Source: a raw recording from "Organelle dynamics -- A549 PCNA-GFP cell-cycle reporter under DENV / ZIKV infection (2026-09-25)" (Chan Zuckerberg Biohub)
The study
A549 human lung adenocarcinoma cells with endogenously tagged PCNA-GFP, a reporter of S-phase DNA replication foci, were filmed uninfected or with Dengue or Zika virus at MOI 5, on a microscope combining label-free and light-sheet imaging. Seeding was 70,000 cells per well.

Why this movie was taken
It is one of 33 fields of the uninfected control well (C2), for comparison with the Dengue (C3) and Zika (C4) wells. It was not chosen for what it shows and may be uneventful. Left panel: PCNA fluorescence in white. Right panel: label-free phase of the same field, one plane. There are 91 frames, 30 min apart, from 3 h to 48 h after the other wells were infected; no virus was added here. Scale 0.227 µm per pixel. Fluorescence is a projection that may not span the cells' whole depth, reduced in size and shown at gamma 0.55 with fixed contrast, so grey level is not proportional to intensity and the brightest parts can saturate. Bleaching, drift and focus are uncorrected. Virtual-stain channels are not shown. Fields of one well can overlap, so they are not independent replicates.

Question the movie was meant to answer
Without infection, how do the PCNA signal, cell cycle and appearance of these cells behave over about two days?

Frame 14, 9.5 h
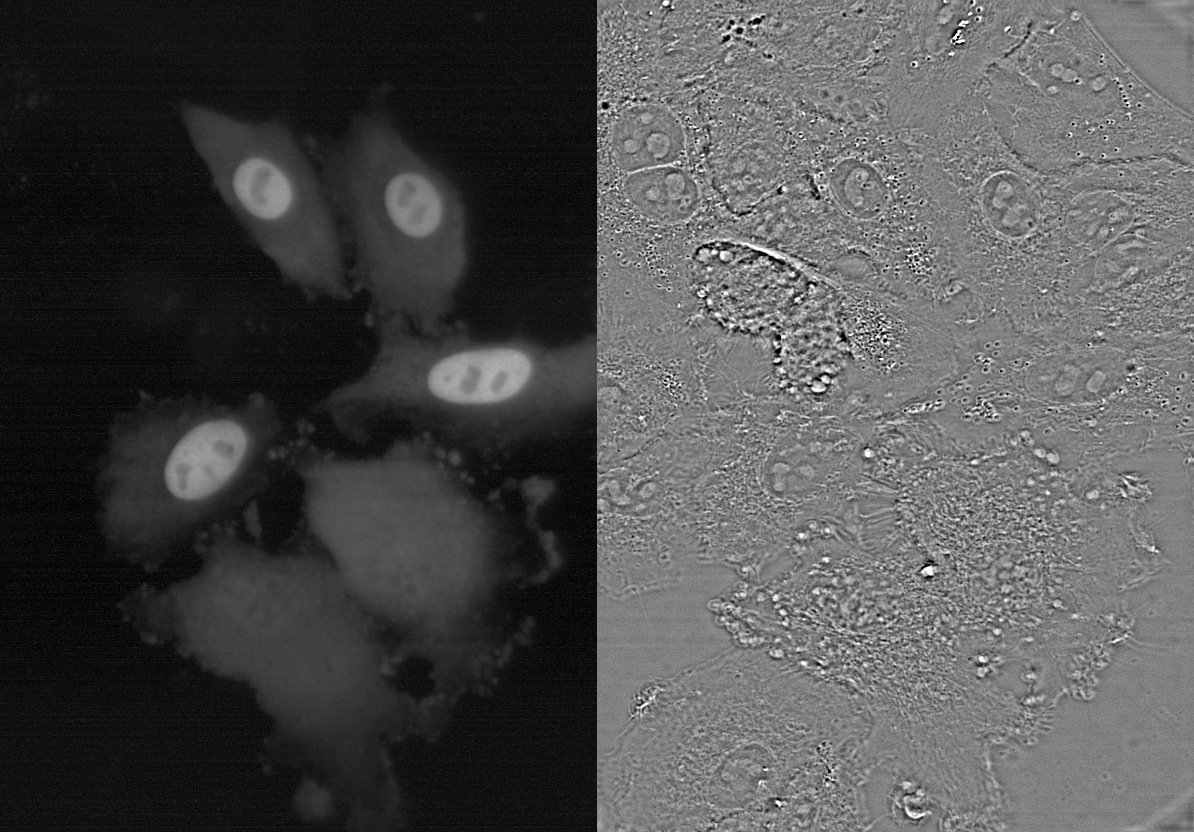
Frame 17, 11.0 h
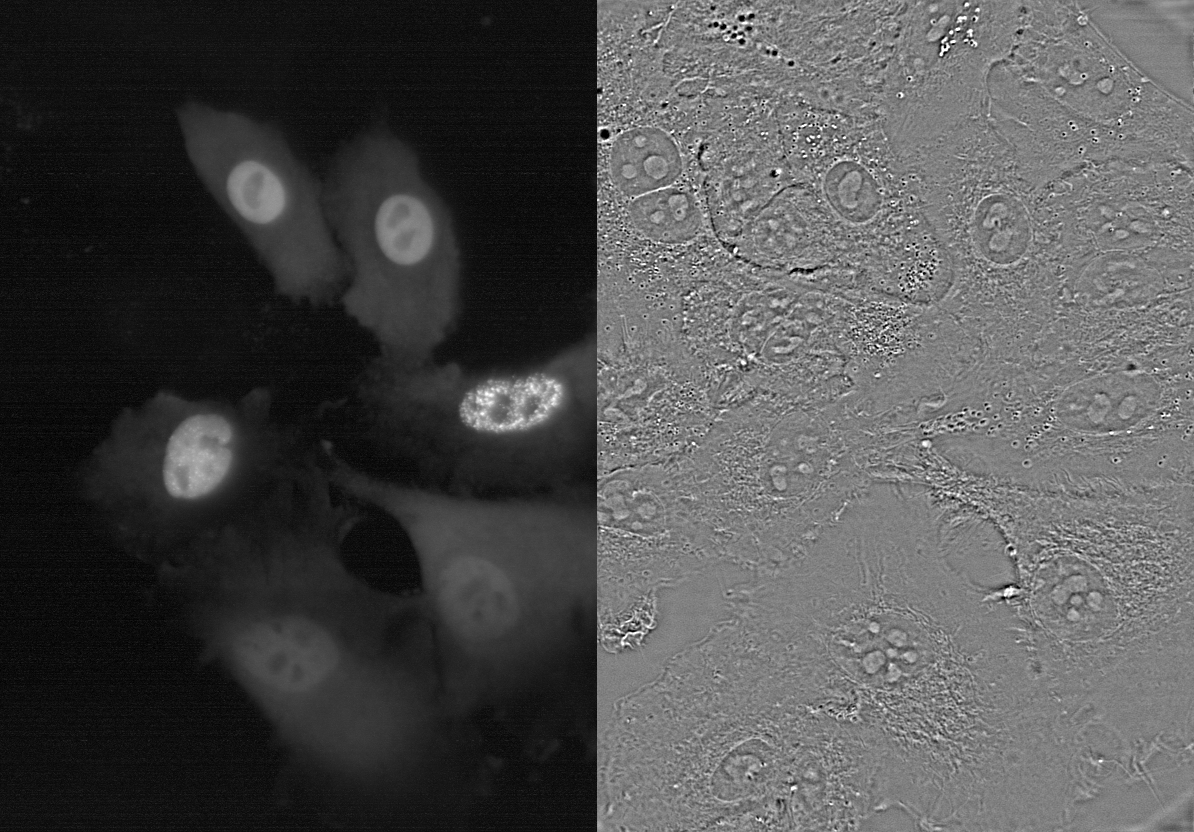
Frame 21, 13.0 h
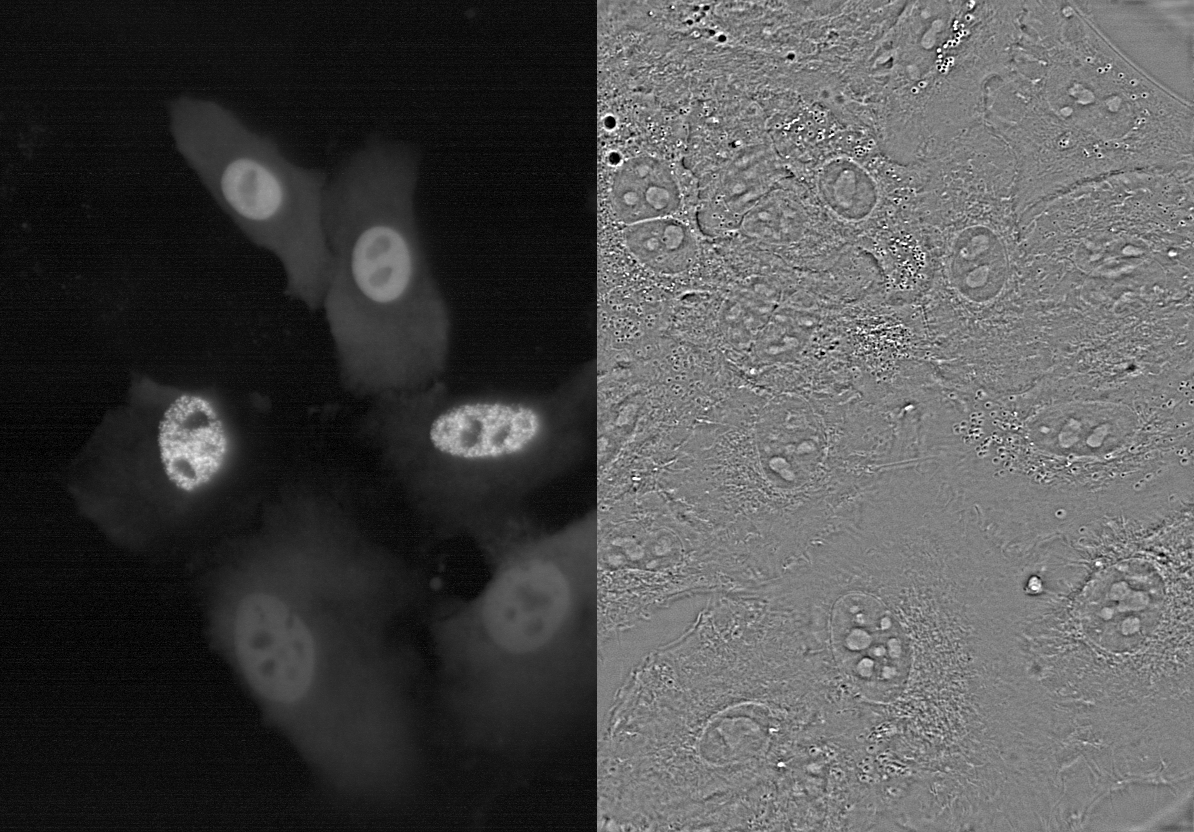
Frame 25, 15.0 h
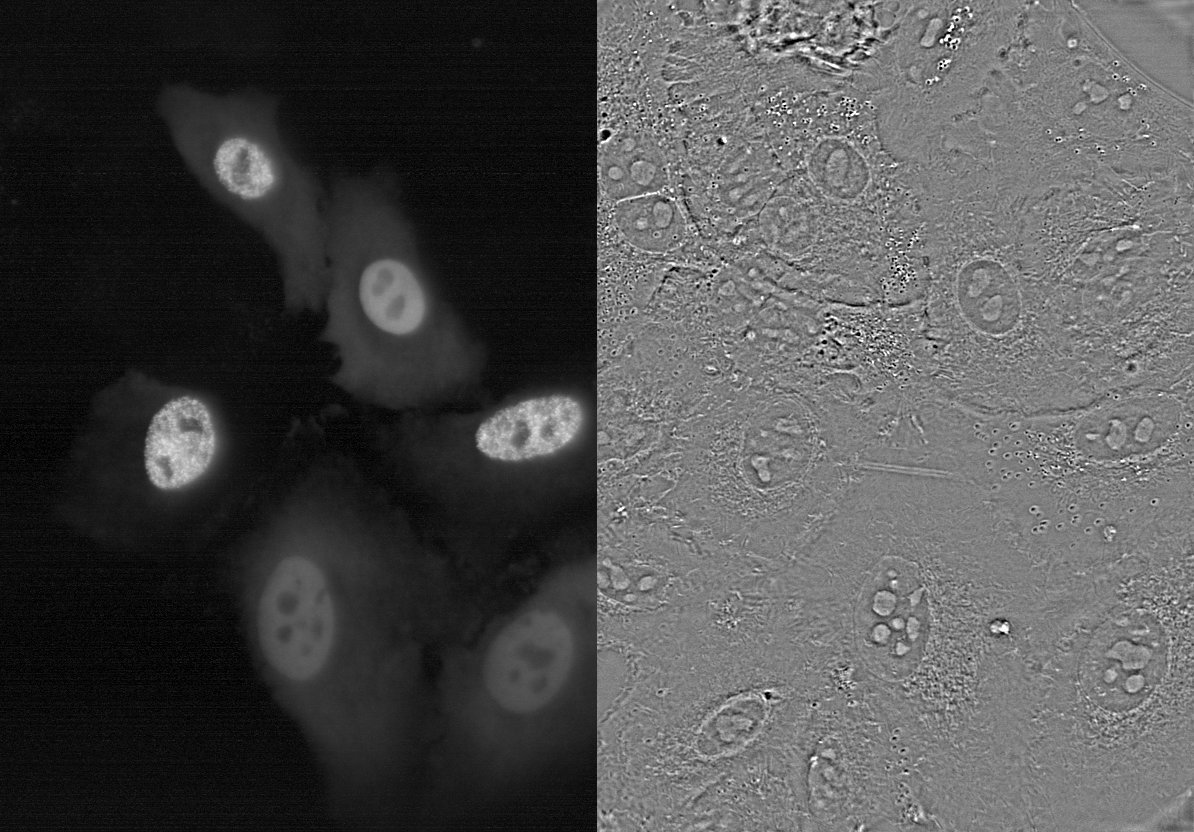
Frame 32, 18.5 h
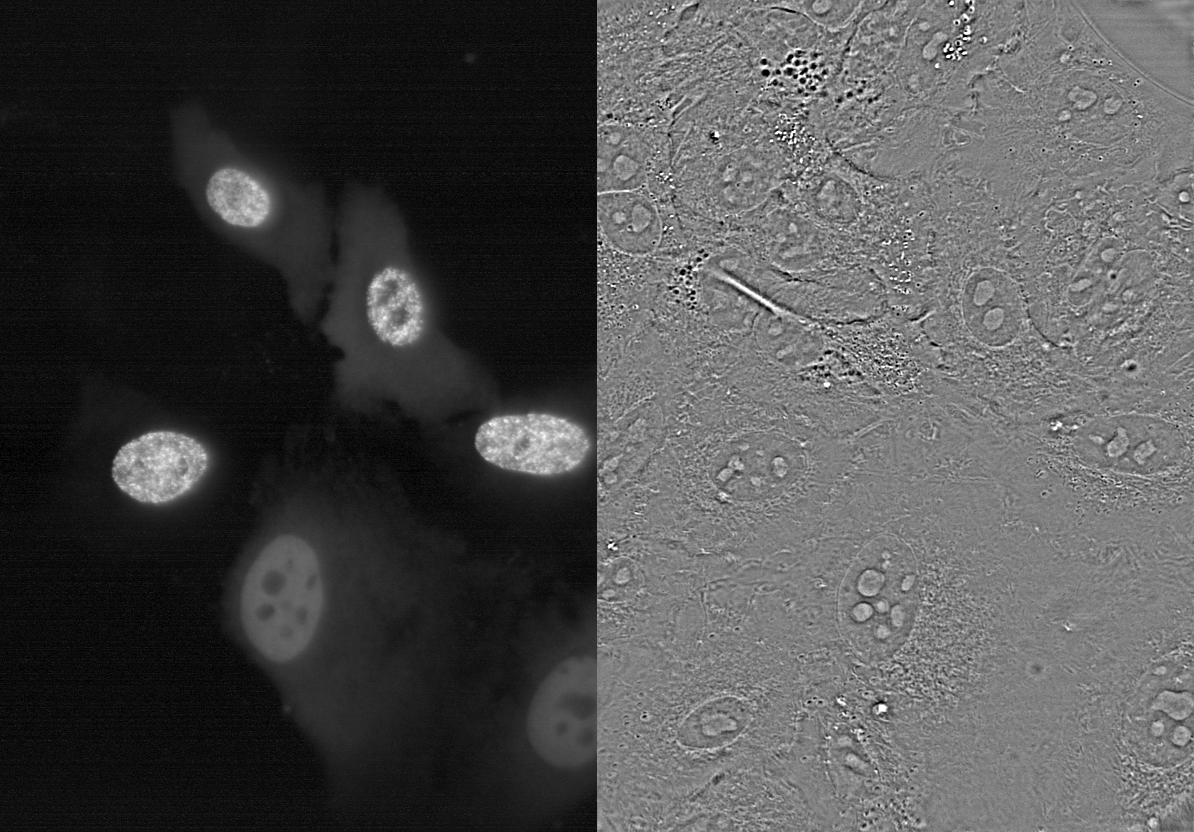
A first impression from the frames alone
One sister stays non-replicating for 39 h while the other enters S at about 13.5 h. Seen: diffuse PCNA without foci from division at 9.0 h to 48.0 h in the left daughter, with an intact, rotating, enlarging nucleus. Its sister has foci at 22.5 h. Even that sister's 13.5 h G1 is longer than the 6-11.5 h of the other followed daughters, so the whole lineage is slow. Established: A549 retain functional p53, so p21-mediated arrest after a mitotic error or inherited damage is possible. Inference: a large, possibly polyploid mother divided into unequal fates. It could be arrested, deeply delayed, or have entered S after leaving view.

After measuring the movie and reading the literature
One twin cell pauses while its sister cycles
In one of eight pairs of sister lung-cancer cells that could be scored, one sister began copying its DNA about 13.5 hours after division while the other showed no sign of doing so for as long as it could be seen (its whole nucleus for 27 hours, a shrinking part of it for 12 more), a split already known from other cultured human cells.

What could not be tested comes first. No DNA label, p21, CDK2 sensor or damage marker exists here, and the pausing cell slides out of the field. Arrest and its cause are therefore inference.

What is seen: a very large A549 cell in an uninfected well divided at about 9 h after a mitosis of 1-1.5 h. In every measured frame from 11 h to 48 h the left daughter's PCNA is smooth; its focus index never exceeds 0.147, against 0.4-0.9 in replicating neighbours. The same test found foci in the equally dim sister at 22.5 h while she was being cut by the field edge. The left nucleus is whole only until about 36 h, so the claim is firm for 27 h and partial for 12 more.

Could the data handling have made this? The same projection, gamma and contrast show foci in the neighbours and the sister, and the nucleus is not saturated. A projection that misses part of the depth could lose a few foci, but not the nucleus-wide pattern of a 14-15 h S phase. Cropping is the real weakness: it hides part of the left nucleus late and the sister's nucleus in frames 43-65.

The sister probably divided again at about 41.5 h (about 75%). A cytoplasm stays in place, and rounding comes 17 h after S onset, against 16.5 and 18 h in two followed cells. Against this, the returning nucleus is much dimmer than the mother's was, and its S would be somewhat short and its foci-free gap before mitosis long.

Count: 1 of 8 scored sister pairs is discordant. The other seven entered S within 2.5 h of each other. One in eight fits the 14% single arrest that Barr et al. report in unperturbed RPE1, so the event is ordinary in kind and frequency. A long wait need not be arrest: both sisters in field 0384 waited 27.5-28.5 h and then replicated. Nuclear PCNA in the left cell dips about 19% and recovers, unlike the loss in quiescent RPE1, but some G1 arrests spare PCNA. Its cytoplasmic signal does fall.

The reader's p53-p21 mechanism is plausible but unmeasured. Short mitosis and a single smooth nucleus give no support to a mitotic error. Polyploidy rests on nuclear size only. A link to large mothers rests on one lineage, and a giant cell in field 0295 showed no split within about 15 h.

No source paper was found. This is one more example of a known split between sisters.

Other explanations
S began after 36 h in the hidden part of the nucleus or was too weak to see: about 10%. For: only part of the nucleus is in view. Against: foci in other cells appear across the whole nucleus, and the visible part of L stays at 0.12-0.15.

S missed earlier, by sampling, dimness, focus or projection: under 3%. Against: S lasts 14-15 h and the equally dim sister's foci were detected.

Wrong identity of L: under 3%. Against: frame-by-frame track and a stable pattern of about six nucleoli from frame 32 to 68.

Mitotic error or long mitosis as the cause: about 10%. For: large mother. Against: mitosis of about 1-1.5 h, one smooth nucleus, no micronucleus seen. PCNA does not mark chromosomes, so a lagging chromosome cannot be excluded.

Large mother alone as the cause: about 10%. Against: R had the same mother and cycled. Untestable with one lineage.

The cell dividing at about 41.5 h is not R: about 25%. For: out of view for frames 43-65; its nuclear PCNA (0.12-0.15) is well below the mother's 0.31-0.40 before mitosis; its S would have ended within 13 h (others 14-15 h) and its foci-free time before mitosis is at least 4 h (others 2.5-3 h, though the mother's was also at least 4 h). Against: cytoplasm present throughout; 17 h from S onset to rounding. This affects only the added claim.

Bleaching or phototoxicity: unlikely. Neighbours cycle and gain PCNA late in the film.

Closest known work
Nearest: PMC5364389 (Barr et al. 2017, opened). Same: endogenous PCNA, unperturbed cells, sister fates; both cycle in 70%, twin arrest 16%, single arrest 14% of 64 divisions, linked to p21 and attributed by the authors to asymmetric inheritance; a 53BP1 focus in only one sister in 29% of 142 divisions. Differs: RPE1, arrest defined as G1 over 10 h, p21 measured. Left as new: one example in A549, with a very large mother and a longer foci-free period; no new principle.

PMC5464964 (Zerjatke et al. 2017, opened). Same: PCNA as sole cell-cycle reporter; 68% of sister pairs had distinct cyclin D1 kinetics and differed in G1 length. Differs: quiescent RPE1 lose PCNA; L largely keeps it.

Abstract only: PMC10359942 (mother p21 and daughter fate under glucose withdrawal); PMC12316910 and PMC12550545 (long mitosis and G1 arrest); PMC8035210 (multinucleation blocks proliferation).

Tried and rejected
- Finding L in overlapping fields: no consistent offset for four same-well movies (synthetic overlap was recovered).
- "The whole lineage is slow because R's G1 is 13.5 h": weak. G1 reaches 12 h in this movie, is about 5 h in 0011 and 27.5-28.5 h in 0384.
- A moving PCNA-positive speck matches a bright phase particle; midbody remnant and debris could not be told apart.
- A second division in 0083 was left out because sisters could not be assigned.
- L's rounded nucleoli were not compared with other cells.
- My first statement that L's PCNA shows no decline was too strong: it dips about 19% between frames 38 and 47.

